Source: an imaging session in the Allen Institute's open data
# A sprinting mouse, a picture it ignores, and a sharp divide in the middle of visual cortex

By its licks, this mouse was poor at its job. It earned water on 39% of the picture changes it was meant to report. Its legs gave a different account. It ran almost without pause, and about 150 ms after a change it began to brake hard. For seven of the eight pictures it braked on 92% of the changes it met at a run. For the eighth it almost never did.

Primary visual cortex (V1) identified the ignored picture perfectly, yet was about a tenth of a second late in marking it as new. The hundreds of abrupt stops also exposed a divide between two sheets of neurons just 38 µm apart. The upper sheet answered pictures first and kept about half of its response when the animal halted. The lower sheet answered later and lost more than two thirds.

## The circuit and the experiment

In the textbook account, signals from the eye pass through the thalamus and enter V1 mainly in layer 4. Layer 4 drives layers 2 and 3 above it, which fire more sparsely and project to other cortical areas. Layer 5, below, sends output to the rest of the brain. Repetition weakens responses along this path, and running strengthens them.

Here one six-month-old female mouse, still in training, stood head-fixed on a freely turning disc. A natural picture appeared for 250 ms every 750 ms, with grey in between. After a variable number of repeats another of eight pictures, here called A to H, took its place. A lick 150–750 ms after the change earned water. The task lasted an hour, with five minutes of blank screen on either side, and was followed by ten showings of a 30-second film.

Excitatory and inhibitory neurons alike carried a fast calcium indicator concentrated in the cell body, and the two kinds cannot be told apart. The recording followed 3,481 cells in eight stacked planes, each 400 µm wide, from 47 to 322 µm deep. Activity is given as the percentage change in a cell's fluorescence (ΔF/F), after removing the glow of surrounding tissue, a step that enlarges deep values most.

Cell bodies were scattered at 47 µm, as expected near layer 1. They were small and tightly packed at 206 and 244 µm, and larger at 283 and 322 µm. I therefore read 84–166 µm as layers 2 and 3, 206–244 µm as roughly layer 4, and the deepest planes as the passage into layer 5. These depths are shallower than usual for those layers and no marker confirms them, so the findings are stated by depth.

## 1. Most misses were changes the mouse had noticed

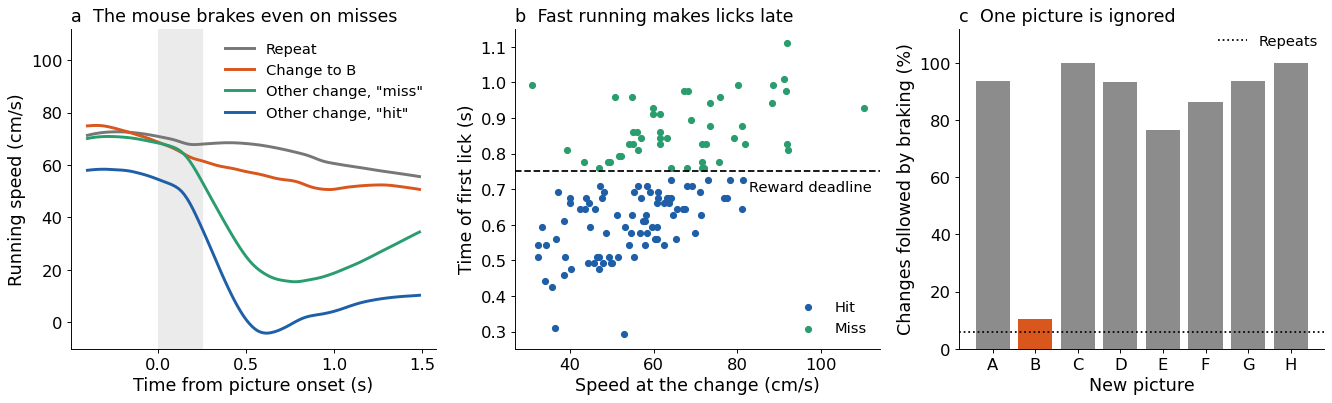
The mouse ran for 92% of the task, at a median of 53 cm/s, and covered about 1.9 km. It met 240 of the 280 scored changes while running faster than 30 cm/s and not already licking. On 197 of these it braked, meaning that it lost more than 25 cm/s in about half a second. It braked after only 6% of repeated pictures, and on 7 of 36 sham changes, when the picture stayed the same. Among the 157 running trials scored as misses, 114 had a clear brake (panel a; shading marks the picture).

The mouse seems to have needed to stop before it could lick. At its first lick the disc was typically still or rolling slightly backwards. Braking removed about 140 cm/s each second, and every extra 10 cm/s of starting speed delayed the lick by 59 ms (panel b). Fifty misses were licks that came just after the deadline.

Yet more than half of the misses with a brake had no lick at all, although the mouse usually came to a full halt. In the first 45 minutes, leaving aside the ignored picture, the hit rate fell only from 57% at 30–50 cm/s to 38% at higher speeds. In the last quarter hour the mouse won none of 40 such changes met above 70 cm/s and seldom even licked, which suggests fading interest. V1's early response was no larger on hits than on misses with a brake.

## 2. V1 identifies the ignored picture at once but is late to mark it as new

Changes to picture B produced a brake on 3 of 29 occasions, against 194 of 211 for the other pictures (panel c above). The failure lasted the whole hour and ran in one direction only. When B was replaced by something else, the mouse braked 34 times out of 34. B and C evoked the most similar patterns of cortical activity of any pair, yet the mouse braked on all five changes from B to C and on none of the five from C to B.

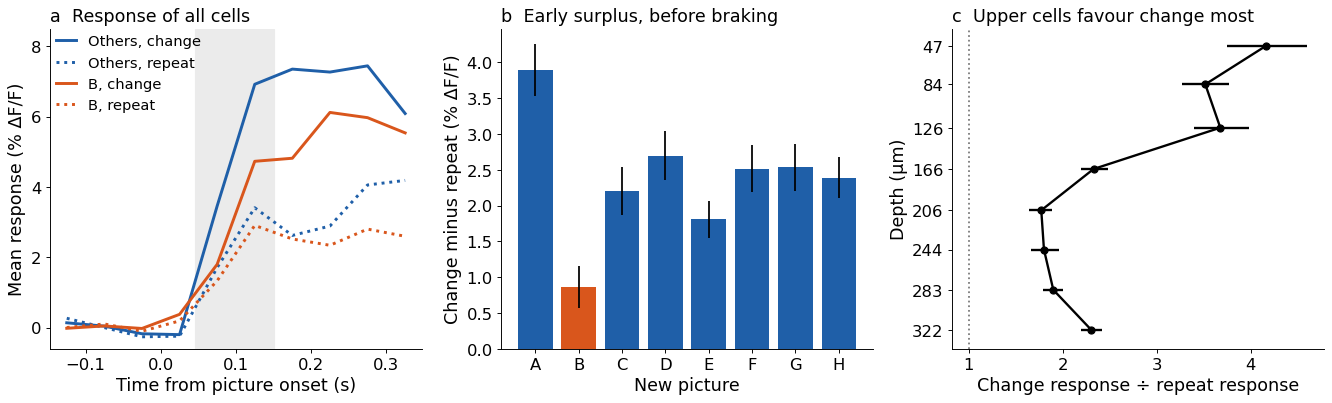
The cortex was not blind to B. This picture drove 18% of cells, within the 16–25% range of the others. Activity 45–150 ms after onset, before braking took hold, identified the new picture on all 240 changes when tested on held-out trials.

What B lacked was an early surplus, the amount by which a picture's first showing outdoes its repeats. Averaged over all cells, the surplus was 1.8–3.9% ΔF/F for the other pictures and 0.9% for B (panels a and b; shading marks the early window). At 244–283 µm it nearly vanished, at 0.4% against 1.8–4.3%.

The other seven pictures also shared an early signature of change. A weighted sum of cells, fitted on the remaining pictures, ranked a change above a repeat 88–99% of the time for each of them, where chance is 50%. For B it managed 67%, although a sum fitted to B itself reached 99%.

B then caught up. At 150–300 ms its surplus was 3.1%, against 2.4–6.2% for the others, and a sum fitted on the other pictures scored 95% on B. V1 thus marked B as new in the ordinary way, only late, and the mouse still ran on.

Earlier work on this task found that mice detect some transitions better in one direction than the other. A model with synapses that weaken during use partly reproduced this asymmetry (Hu and colleagues, 2021, PLoS Computational Biology). In such a scheme, a new picture is noticed because it arrives through rested synapses and makes a burst. My guess is that B recruits few rested inputs at first, and that the mouse brakes on the earliest part of the burst.

B is only one example, however, and the size of the early burst in this patch did not decide single trials: the mouse braked on 24 of 25 other changes whose early response, at 166 µm and below, was weaker than B's average. Its 17 failures to brake for other pictures came with a summed response of normal size, and 13 of them fell in the last quarter hour. The decision presumably draws on much more cortex than this patch.

## 3. The preference for change doubles towards the surface

Cells at 244–283 µm responded 1.8 times as strongly to a change as to a repeat. Cells at 47–126 µm responded about 3.6 times as strongly, and those at 322 µm 2.3 times (panel c above). The main step lay between 166 and 126 µm. Stray screen light makes the upper figure approximate. When strongly responsive cells were compared on their own best picture, the difference narrowed but held, at 2.8 above and 1.8 in the middle.

Most of the loss came with a single repeat. On changes that the mouse ran straight through, so that stopping could not interfere, the upper cells' mean response fell from 4.2% to 1.5% on the second flash and 1.1% on the third.

The upper cells thus stress what is new, yet on their own they still identified a repeated picture on 99% of flashes. A probable cause of the gradient is that adaptation accumulates at each synapse. A high firing threshold in the upper cells would also turn a modest loss of input into a large loss of output. The recording cannot separate the two.

## 4. Stopping weakens the whole column and briefly shuts down one band

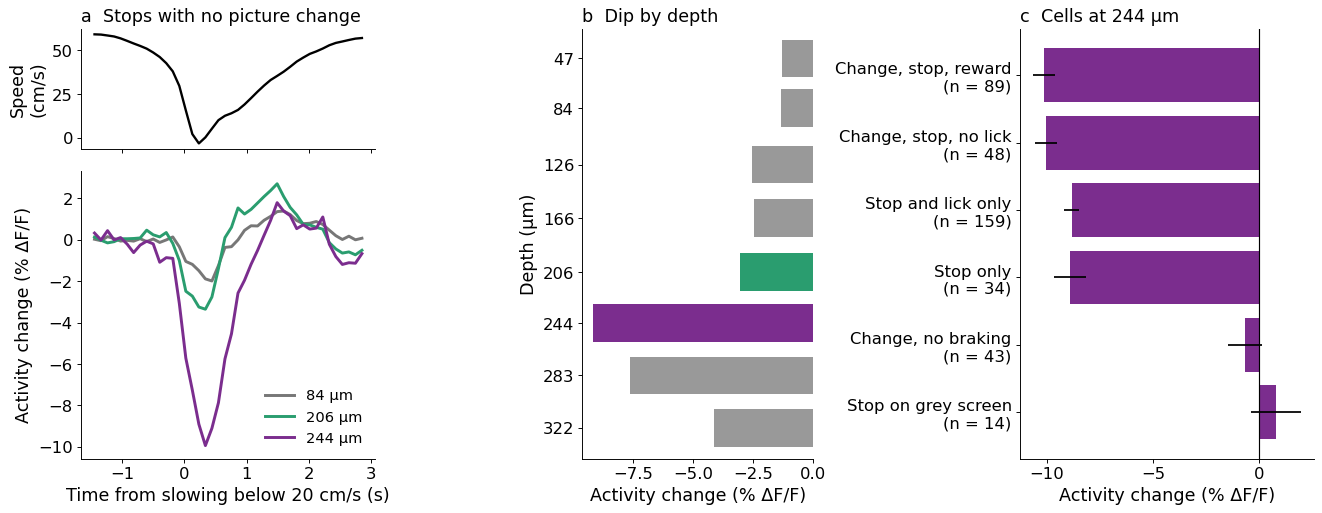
The mouse made 397 abrupt stops during the task. At 244 µm, mean activity fell on 97% of them, by an average of 9.2% ΔF/F. That is about twice the rise produced there by a repeated picture. The dip was 7.6% at 283 µm, but only 3.0% at 206 µm and 1.3% at 84 µm (panel b). At 244 µm, 70% of cells reliably lost more than 5% ΔF/F and just 1% gained as much. At 206 µm, 30% showed such a loss.

Activity fell furthest where there was most to lose. During running, cells averaged 10% ΔF/F at 244 µm and 6% at 206 µm. Equally active cells at the two depths dipped by similar amounts, about 8% and 6%.

The dip was deepest about a third of a second after speed fell below 20 cm/s, lasted about three quarters of a second, and gave way to a small overshoot as the mouse sped up again (panel a).

It needed no reward, lick or picture change. Stops with all three lowered activity at 244 µm by 10.1%, and stops with none of them by 8.9%. Changes without braking lowered it by only 0.7% (panel c). The deep suppression that follows most picture changes therefore belongs to the stop.

Visual responses shrank throughout the column. At 244 µm, a cell's best picture evoked 21% ΔF/F during running and 6% just after a stop. Cells at other depths, including 206 µm, lost roughly half of their response. The picture could still be identified from the whole population on 89% of the flashes that followed a change and found the mouse nearly still, against almost 100% during running.

Braking does shift the brain slightly, but movement is an unlikely explanation. Cell bodies slipping through the focal plane should brighten as well as dim. Uncorrected fluorescence fell three times as much at 244 µm as at 126 µm, which was imaged at the same instant. A few percent of optical dimming also could not remove two thirds of a visual response.

Unexpectedly, the 14 stops made in front of a blank screen produced no clear dip. They were gentler, but comparably gentle stops in the task still lowered activity by 5.5%. The effect seems to need visual drive, or the state that goes with it. In the task's few longer pauses, cells at 244 µm stayed well below their running level, while those at 84–166 µm regained or slightly exceeded theirs.

Other work shows that running strengthens responses already in the visual thalamus (Aydın and colleagues, 2018, Nature Communications). Its effect on excitatory V1 cells largely disappears in darkness (Pakan and colleagues, 2016, eLife). My guess is that each stop withdraws a boost to thalamic input, and that the cells most dependent on that boost fall furthest. The Pakan study, however, found layers 4 and 2/3 to behave alike, so the depth profile here needs repeating. Eye movements were not examined, and a squint or gaze shift during braking could also reduce visual drive.

## 5. A fast sheet of cells lies directly above a slow one

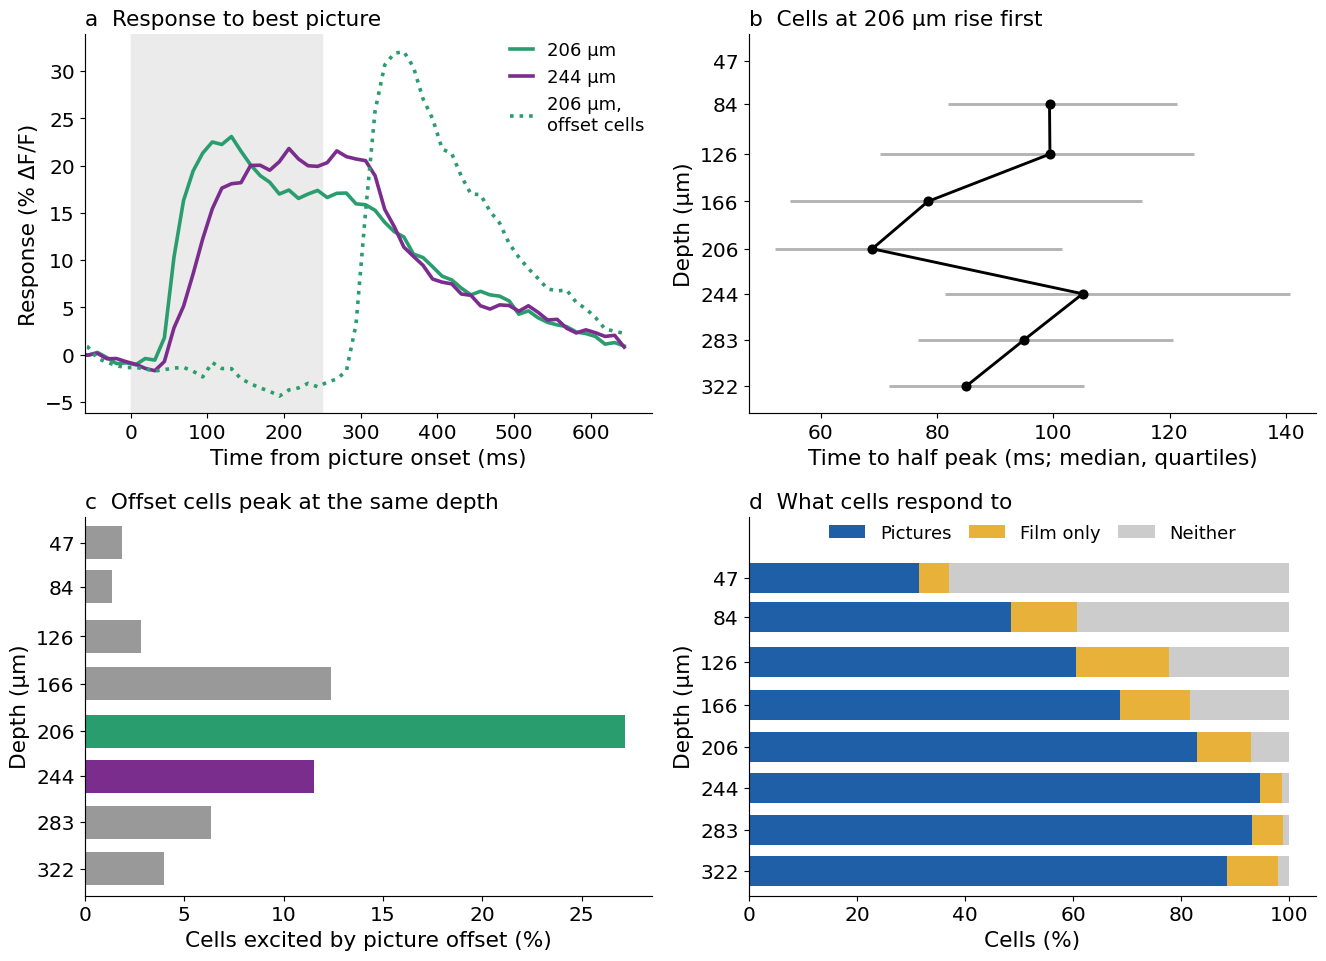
The same boundary appeared in response timing. Well-driven cells at 206 µm reached half their peak a median of 69 ms after picture onset. Cells at 244 µm took 105 ms, as long as at any depth (panels a and b). Half of the cells at 206 µm got there within 70 ms, against 16% at 244 µm.

Across the column the order was 206 µm first, then 166 µm at 78 ms and 322 µm at 85 ms. Cells at 283 µm followed at 95 ms, and those at 84–126 µm at 99 ms. The upward sequence fits the textbook flow from layer 4 to layers 2 and 3, but the slow cells at 244 µm, also presumed to be layer 4, do not.

The fast sheet also marked both edges of a flash. Responses were stronger early than late in 60% of its well-driven cells, against 22% at 244 µm. For at least one picture, 27% of all cells at 206 µm gave a fresh burst of 10% ΔF/F or more when it vanished. About 12% did so in each neighbouring plane, and no more than 3% at 126 µm and above (panel c).

A clock error cannot account for the lead. A faint trace of screen light reached every plane and showed their timing to agree within 3 ms. The lead held for each of the eight pictures, for weak and strong responses, and without any correction for surrounding tissue. Speed and stopping were also loosely linked within a plane: at 206 µm, the fast cells dipped by 1.7% at stops and the slower ones by 4.2%. Even the fast cells, though, lost 40% of their response to their best picture.

The cells form a continuum whose balance shifts steeply with depth. At one end they signal onsets and offsets quickly and depend less on locomotion. At the other they carry a slower, sustained signal that depends heavily on running. They may receive different thalamic channels, or the slow cells may build their response through local connections. Both ideas are guesses. The first sits awkwardly with the Aydın study, in which running favoured transient thalamic cells.

## 6. A repeated picture is coded densely in the middle and sparsely at the top

A typical repeated picture reliably raised activity by more than 5% ΔF/F in 34% of cells at 244–283 µm, but in only 6% at 47–126 µm. At least one picture did so in 86% of cells at 244 µm and 23% at 84 µm. A driven cell typically answered three of the eight pictures at 244 µm and below, and one at 84–126 µm. The most responsive twentieth of cells supplied 43% of the summed excitation above and 22% in the middle.

Repetition made much of this gap. On a picture's first showing, the share of driven cells was only 1.5 times as large in the middle as above.

Large calcium events, those exceeding five times a cell's noise, were brief and infrequent. The median cell produced 3.7 a minute, each reaching about 80% ΔF/F and lasting about a quarter of a second at half height. Upper cells produced 2.5 a minute and cells at 244–283 µm 5.4, despite a stricter effective threshold there. The busiest tenth of cells made 28% of all events. These events are probably bursts, and many single spikes will have gone uncounted.

The thinning towards the surface is what one would expect if upper cells need a particular combination of rested inputs to overcome inhibition.

## 7. Cells that answer nothing are active, and sit near the surface

Three quarters of all cells had some clear response to the pictures, counting excitation, suppression, offsets and responses confined to changes. Of the remaining 882, 40% followed the film reliably from one showing to the next. Much apparent silence therefore reflected the small set of pictures.

That left 15% of cells with no clear response to anything shown (panel d above). They made up 63% of the small sample at 47 µm, 39% at 84 µm and 1–2% from 244 µm down. They were nearly as bright as other cells, and 89% produced at least ten large events during the task. Their median rate was lower, at 1.2 a minute against 4.3. Only 8% changed substantially at stops, so they were not a hidden population of running cells.

The 15% depends on where the line is drawn. If any statistically detectable modulation counts, however tiny, only 2% remain, but such faint signals may come from neighbouring cells. The likeliest reading is that these are working, selective neurons whose preferred stimulus never appeared.

## What the session adds up to

In this one mouse, the first 150 ms of V1 activity carried both the identity of a picture and a surplus that marked it as new. The one picture whose surplus came late was ignored, although its identity was perfectly legible. A noticed change often earned no water, because the mouse licked too late or not at all. Stops came with weaker responses across the column, most of all in a slow, densely responsive band of cells lying just beneath the fastest ones. None of these links was tested by intervention, and one session cannot show whether further training would teach the mouse to notice B.

